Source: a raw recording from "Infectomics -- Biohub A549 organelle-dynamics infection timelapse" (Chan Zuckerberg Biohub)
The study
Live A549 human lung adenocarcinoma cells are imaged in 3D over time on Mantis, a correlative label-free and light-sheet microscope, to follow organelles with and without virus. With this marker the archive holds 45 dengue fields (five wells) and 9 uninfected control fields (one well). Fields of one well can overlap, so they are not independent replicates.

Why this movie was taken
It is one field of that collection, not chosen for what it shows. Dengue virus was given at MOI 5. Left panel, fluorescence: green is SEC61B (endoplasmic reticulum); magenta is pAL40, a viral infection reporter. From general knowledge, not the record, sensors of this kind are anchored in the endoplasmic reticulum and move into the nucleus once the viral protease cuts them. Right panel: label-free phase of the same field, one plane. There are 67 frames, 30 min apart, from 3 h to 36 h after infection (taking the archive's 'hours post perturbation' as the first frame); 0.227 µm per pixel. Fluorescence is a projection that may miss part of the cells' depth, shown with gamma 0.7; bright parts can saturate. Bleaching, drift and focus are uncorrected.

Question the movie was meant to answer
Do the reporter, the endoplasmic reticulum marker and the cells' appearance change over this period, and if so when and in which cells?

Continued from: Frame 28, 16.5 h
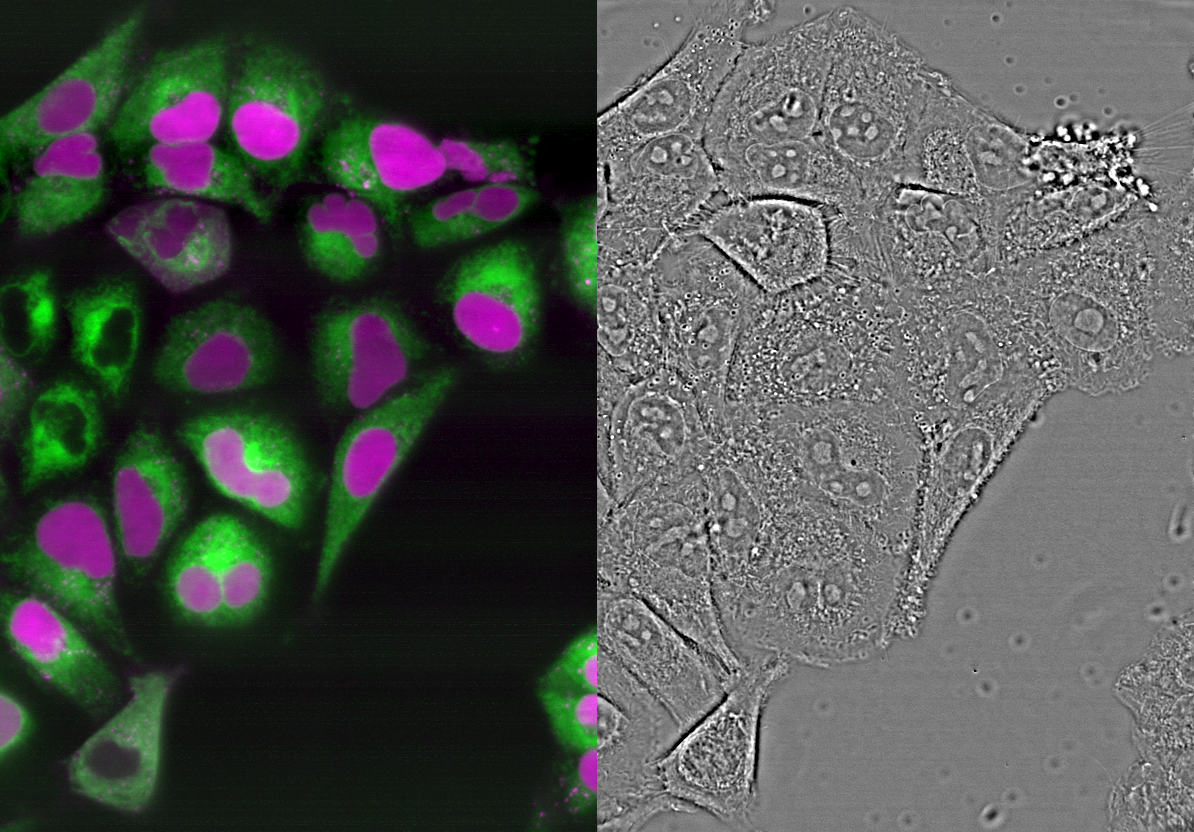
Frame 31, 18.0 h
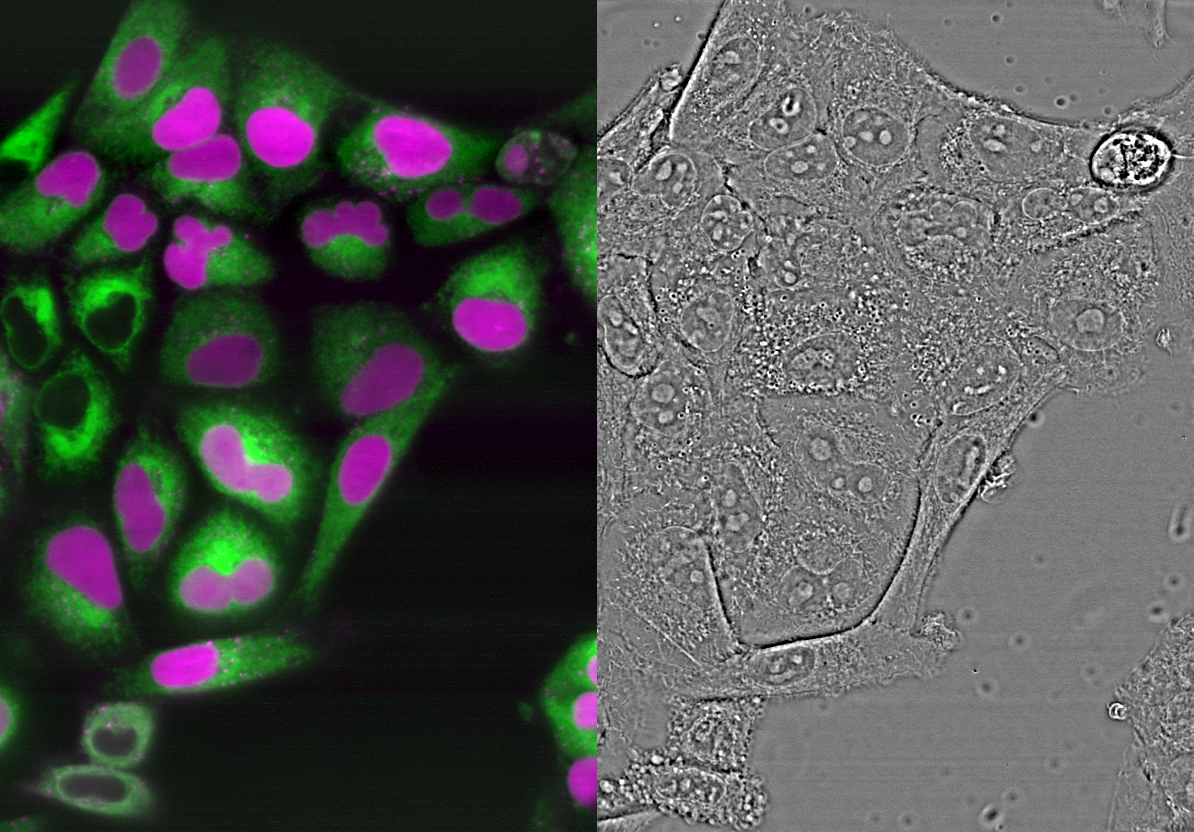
Two divisions now provide a useful built-in comparison for the reporter. The large cell in the upper cluster was indeed in mitosis: by 17 h it is two daughters whose nuclei regain pAL40, brightening by 18 h as they become strongly lobed. The reporter-expressing cell near the bottom rounds up with a chromosome plate at 17 h, so its last contraction was probably mitotic entry. Its two daughters have dark nuclei by 17.5 h and still do at 18 h, with pAL40 overlapping SEC61B in the cytoplasm. This fits uncut, ER-anchored reporter and weakens mitotic mixing as a cause of nuclear signal; that lineage is probably uninfected or has too little protease.

The dying upper-right cell rounds into a shrunken, vacuolated body with only a small pAL40 remnant, supporting death. The bright-nucleus cell on the lower left migrates along the free edge, so reporter cleavage does not prevent motility. Elsewhere nuclear pAL40 is still creeping upward in many cells, and the juxtanuclear SEC61B patches persist.

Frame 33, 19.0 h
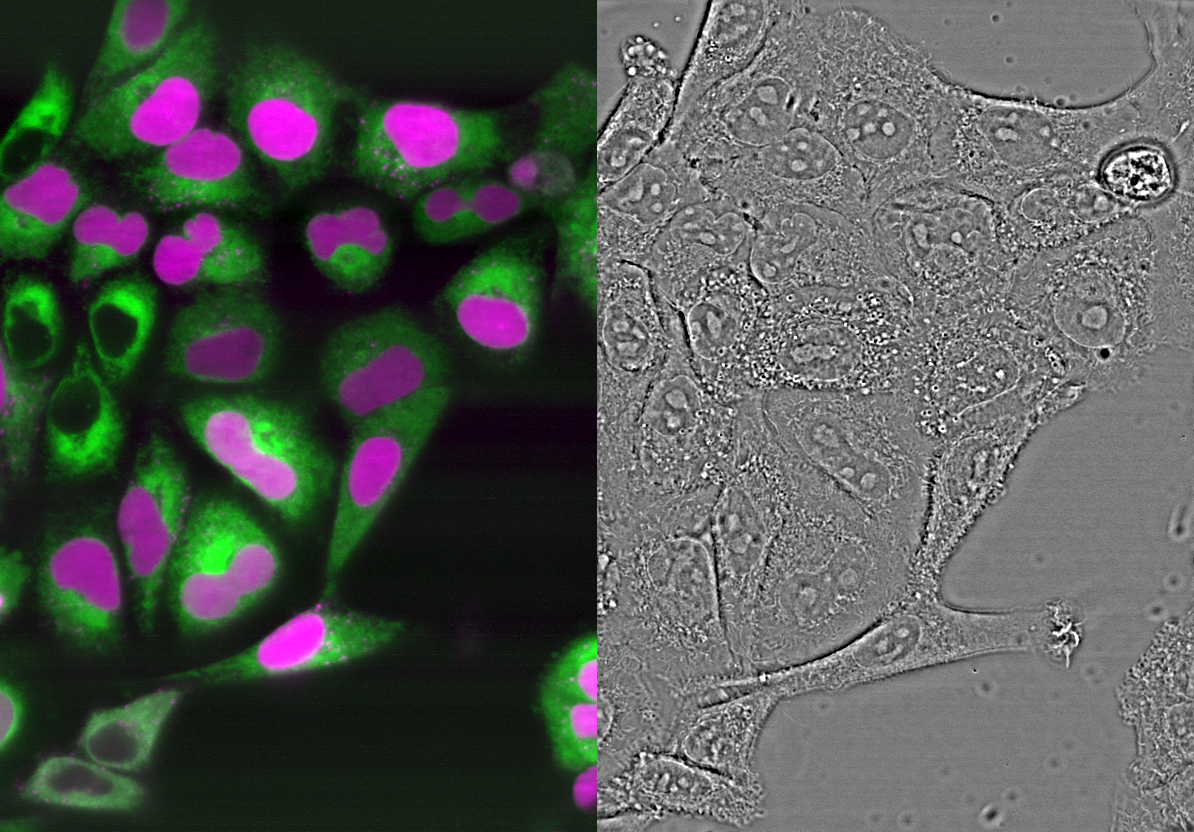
The late-dividing pair near the bottom keeps its reporter largely uncut as it returns to interphase. These daughters spread again, but their nuclei stay darker than the cytoplasm and gain no pAL40 between 18 and 19 h. The little signal over them is matched by SEC61B, so it is probably cytoplasmic haze above and below the nucleus. By contrast, the daughters from the upper cluster refilled their nuclei within about an hour of dividing. The comparison strengthens the view that this lineage is uninfected or has too little protease, though late cleavage is not excluded.

The bright-nucleus cell just above crawls along the free edge by about 25 µm in an hour, pushing out a ruffled protrusion and drawing out a thin tail. SEC61B stops short of the ruffled tip, as expected where actin drives the advance ahead of the ER.

The juxtanuclear ER patches persist; the lower strong-SEC61B daughter's looks more compact, while its sister's nucleus straightens. The dying cell shrinks and loses much of its remaining SEC61B signal, keeping a small pAL40 remnant at its side.

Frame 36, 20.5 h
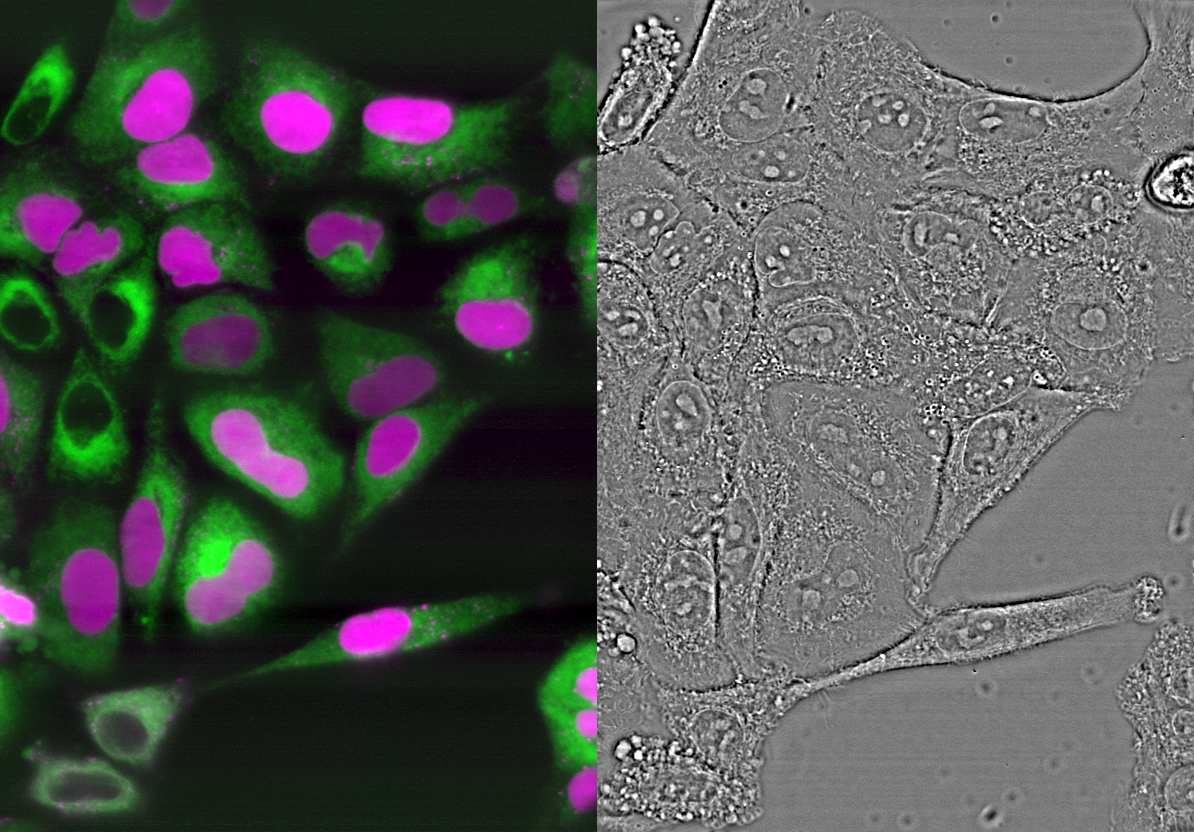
The ER patch proves reversible in one strong-SEC61B daughter, which is hard to square with a stable viral replication site. At 19.5 h its SEC61B forms a ring around a small dark centre, possibly the Golgi or centrosome region; by 20 h the ring has dispersed through the cytoplasm and remains so. Its sister keeps a dense patch in the nuclear concavity. Both nuclei hold similar pAL40, so ER condensation does not track reporter cleavage here.

The late-dividing pair still holds pAL40 mainly in the cytoplasm around dark nuclei. The lower cell becomes crowded with round blebs or vacuoles in phase, suggesting stress, with little nuclear reporter.

At the left margin, a compact, very bright pAL40 nucleus appears by 20 h beside bleb-like bodies, perhaps a second dying cell, though it is only partly visible. The free-edge cell crawls on, and nuclear pAL40 elsewhere stays stable.

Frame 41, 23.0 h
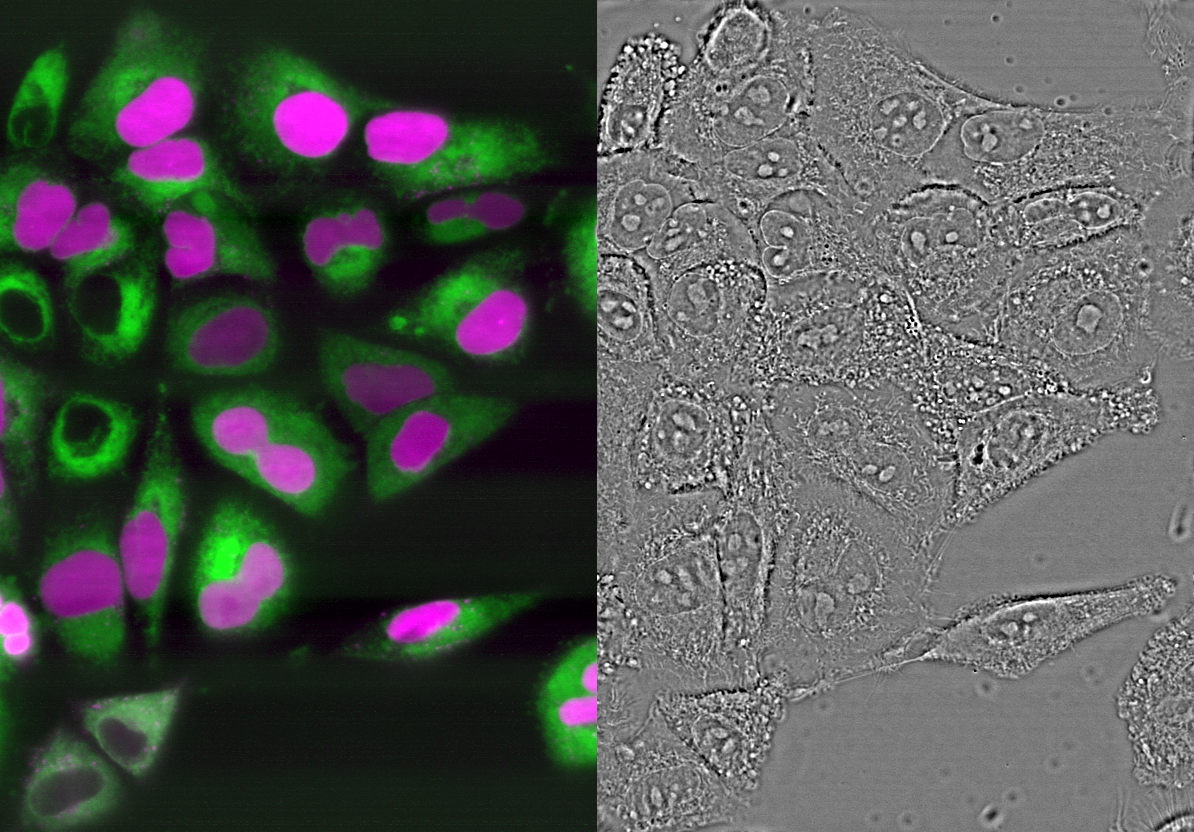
The left-margin cell's very bright pAL40 nucleus now shows as two or more rounded bodies that stay separate from 22 h. That could be apoptotic fragmentation, but a lobed nucleus in a living, thick cell would look similar. The bodies stay bright and sharp, unlike the fading remnants of the corpse at upper right, and the cell is cut by the field edge, so I do not call it dead.

Stress is not always terminal. The lower late-dividing daughter loses most of its blebs and spreads again by 23 h, so that blebbing was probably slow or disturbed post-mitotic respreading. Both sisters still hold pAL40 mainly outside the nucleus, so hours after mitosis, delayed import no longer explains their dark nuclei; little reporter has been cut there.

The upper strong-SEC61B daughter's nucleus tightens at its waist into two lobes from about 21.5 h, yet the cell stays flat and keeps pAL40 inside, pointing to nuclear deformation rather than mitosis. Its sister keeps its dense ER patch. A reporter-poor neighbour retracts its pointed process and rounds up, drawing its ER around the nucleus. Nuclear pAL40 elsewhere shows no sustained rise, suggesting a plateau, although bright nuclei may be saturated.

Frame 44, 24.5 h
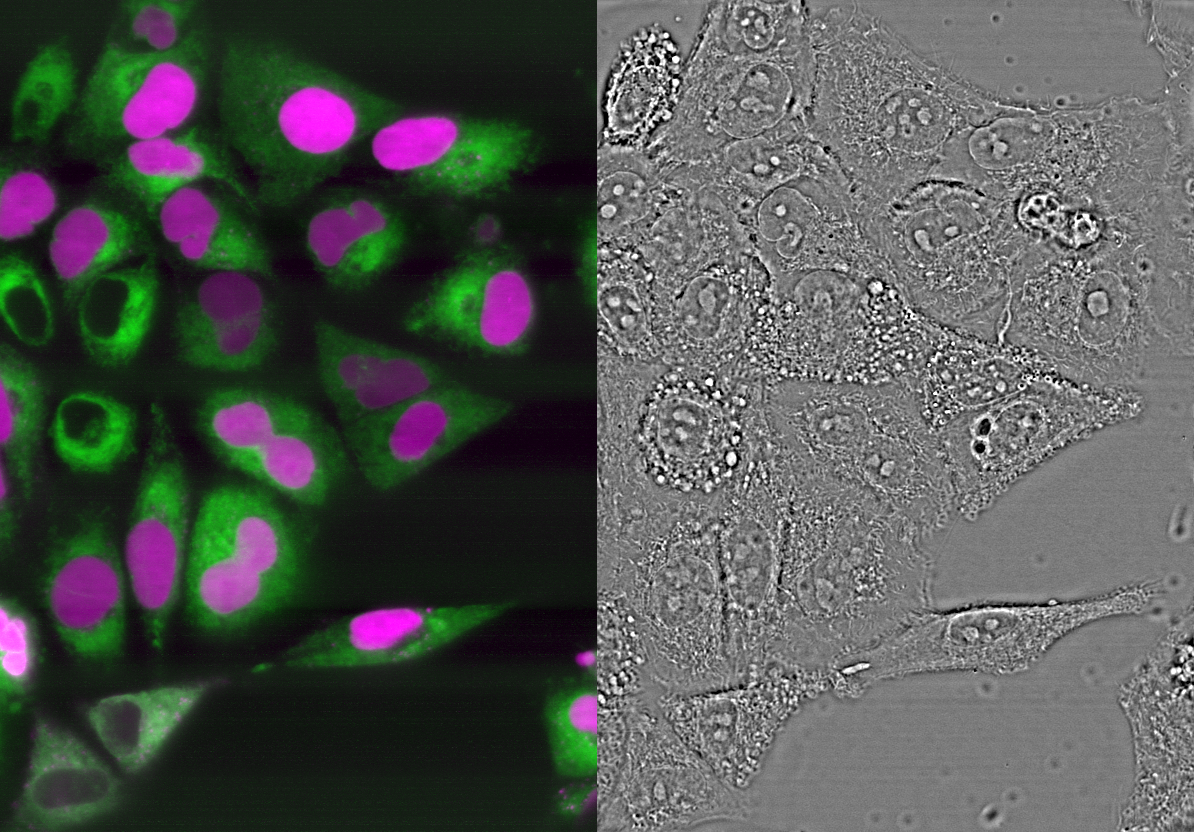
A second reporter-positive cell fully inside the field now appears to die, quickly. The narrow upper-right cell with the bilobed nucleus keeps its form at 23.5 h, shrivels by 24 h and by 24.5 h is two rounded, vacuolated bodies. Its nuclear pAL40 almost vanishes, probably because the envelope or plasma membrane leaks, although fragments could also have left the imaged depth. Fragmentation favours apoptosis; dengue remains a possible, unproven cause.

The second strong-SEC61B daughter now loses its ER patch too: dense at 23.5 h, it has spread through the cytoplasm by 24 h and stays so, while nuclear pAL40 holds steady. With both patches reversible, a cycling of ER or Golgi-region crowding fits better than a stable viral replication site.

The reporter-poor neighbour is ringed by blebs yet keeps a closed SEC61B nuclear rim, so it is stressed or detaching rather than dividing. The late-dividing pair's nuclei remain dark, so the reporter plateau still excludes them.

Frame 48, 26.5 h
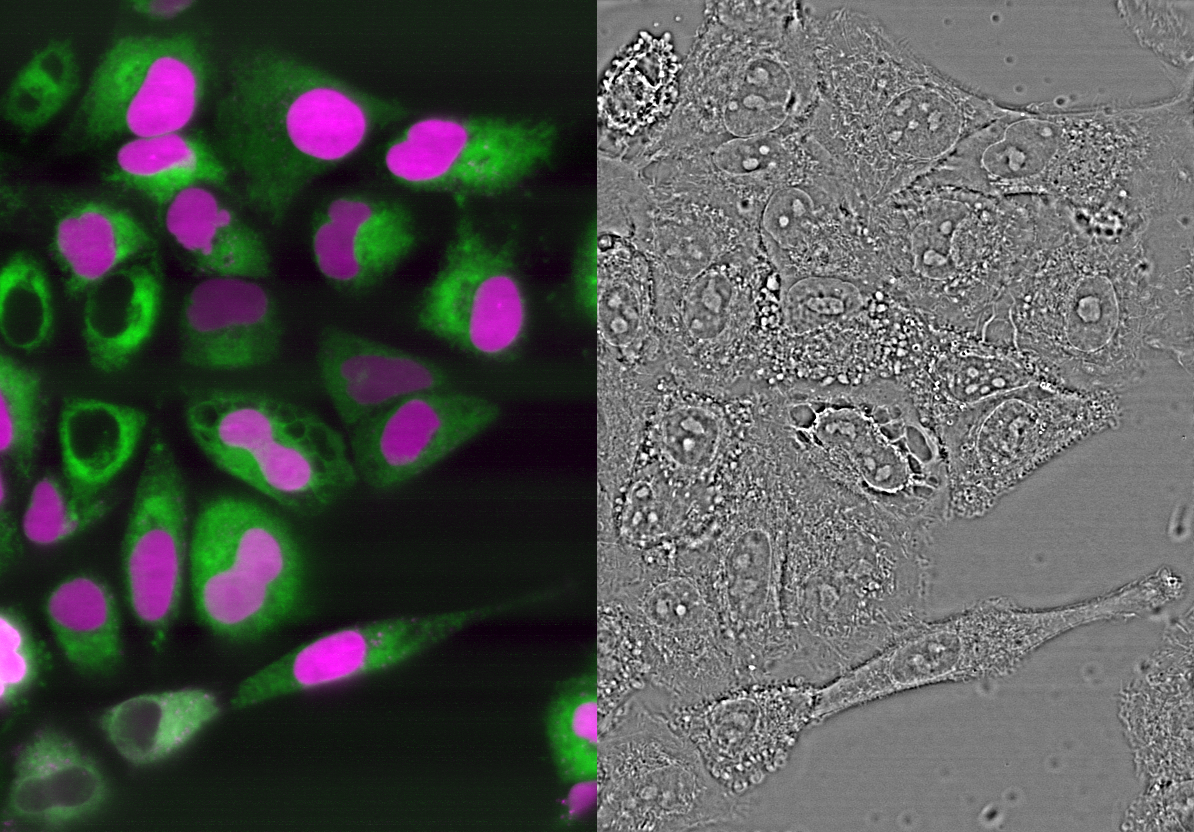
The upper strong-SEC61B daughter is suddenly becoming vacuolated, the clearest ER disturbance so far. It is flat until 25.5 h, its margin turns mottled by 26 h, and by 26.5 h large round spaces there squeeze SEC61B into thin strands between them, while its two-lobed nucleus keeps pAL40. In other work, Zika virus, a related flavivirus, can trigger vacuoles derived from the ER (PMC6971992). Swollen endosomes or plasma-membrane blebs could look similar, and its sister, with comparable nuclear reporter, shows none. Uninfected control fields showed no such vacuoles, so a viral contribution is plausible but not shown in this cell.

Reporter-positive cells still divide. The lower-left cell's nucleus notches at 25 h; at 25.5 h it is rounded on retraction fibres, pAL40 dispersed. By 26 h two daughters hold nuclear reporter again, stronger by 26.5 h, consistent with reimport of cut reporter.

The blebbing reporter-poor neighbour spreads again, so it was not dying. The upper-right corpse dwindles to fragments. The late-dividing pair's nuclei stay dark.

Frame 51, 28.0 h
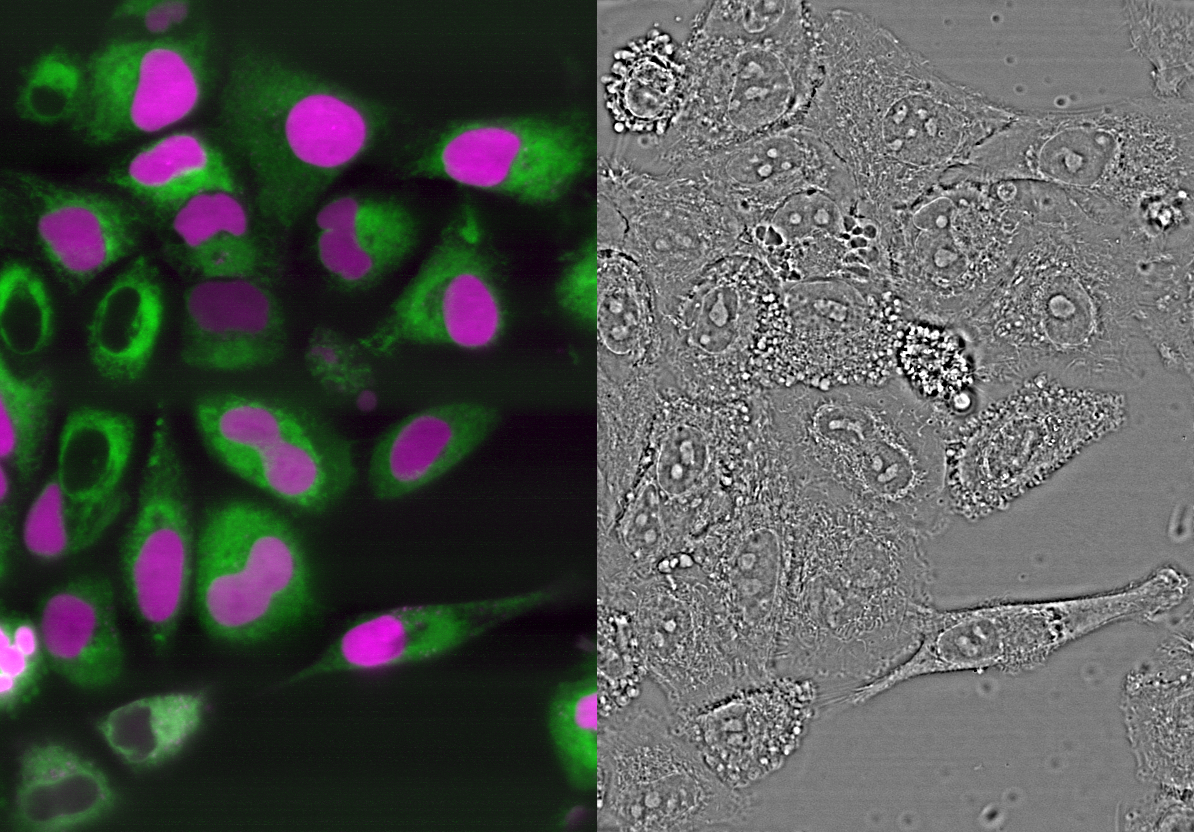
A third reporter-positive cell within the field now dies, within about an hour. At 26.5 h this upper-cluster cell is still spread beside its free-edge neighbour, though phase-bright vesicles have crowded it since about 20 h. By 27 h it has contracted and is blebbing, and by 27.5 h SEC61B is broken into small bodies and pAL40 into a few fragments, which suggests apoptosis. At 23 h its nuclear pAL40 was one of the three lowest among reporter-positive cells, and the cell that died at 24 h was lower still, while brighter cells survive. High nuclear reporter thus does not mark cells for death; these dim nuclei may reflect cells already making less reporter. A dengue cause remains unproven here.

The vacuolated strong-SEC61B daughter recovers instead. Its spaces shrink by 27.5 h and are nearly gone by 28 h as SEC61B refills the cytoplasm and its nuclear pAL40 stays put. The disturbance is therefore reversible, not a step that must end in death. Similar phase vacuoles now flank a cell higher in the cluster, whose nucleus has changed from budded to indented.

The late-dividing pair's nuclei remain dark, and nuclear pAL40 elsewhere shows no clear change.

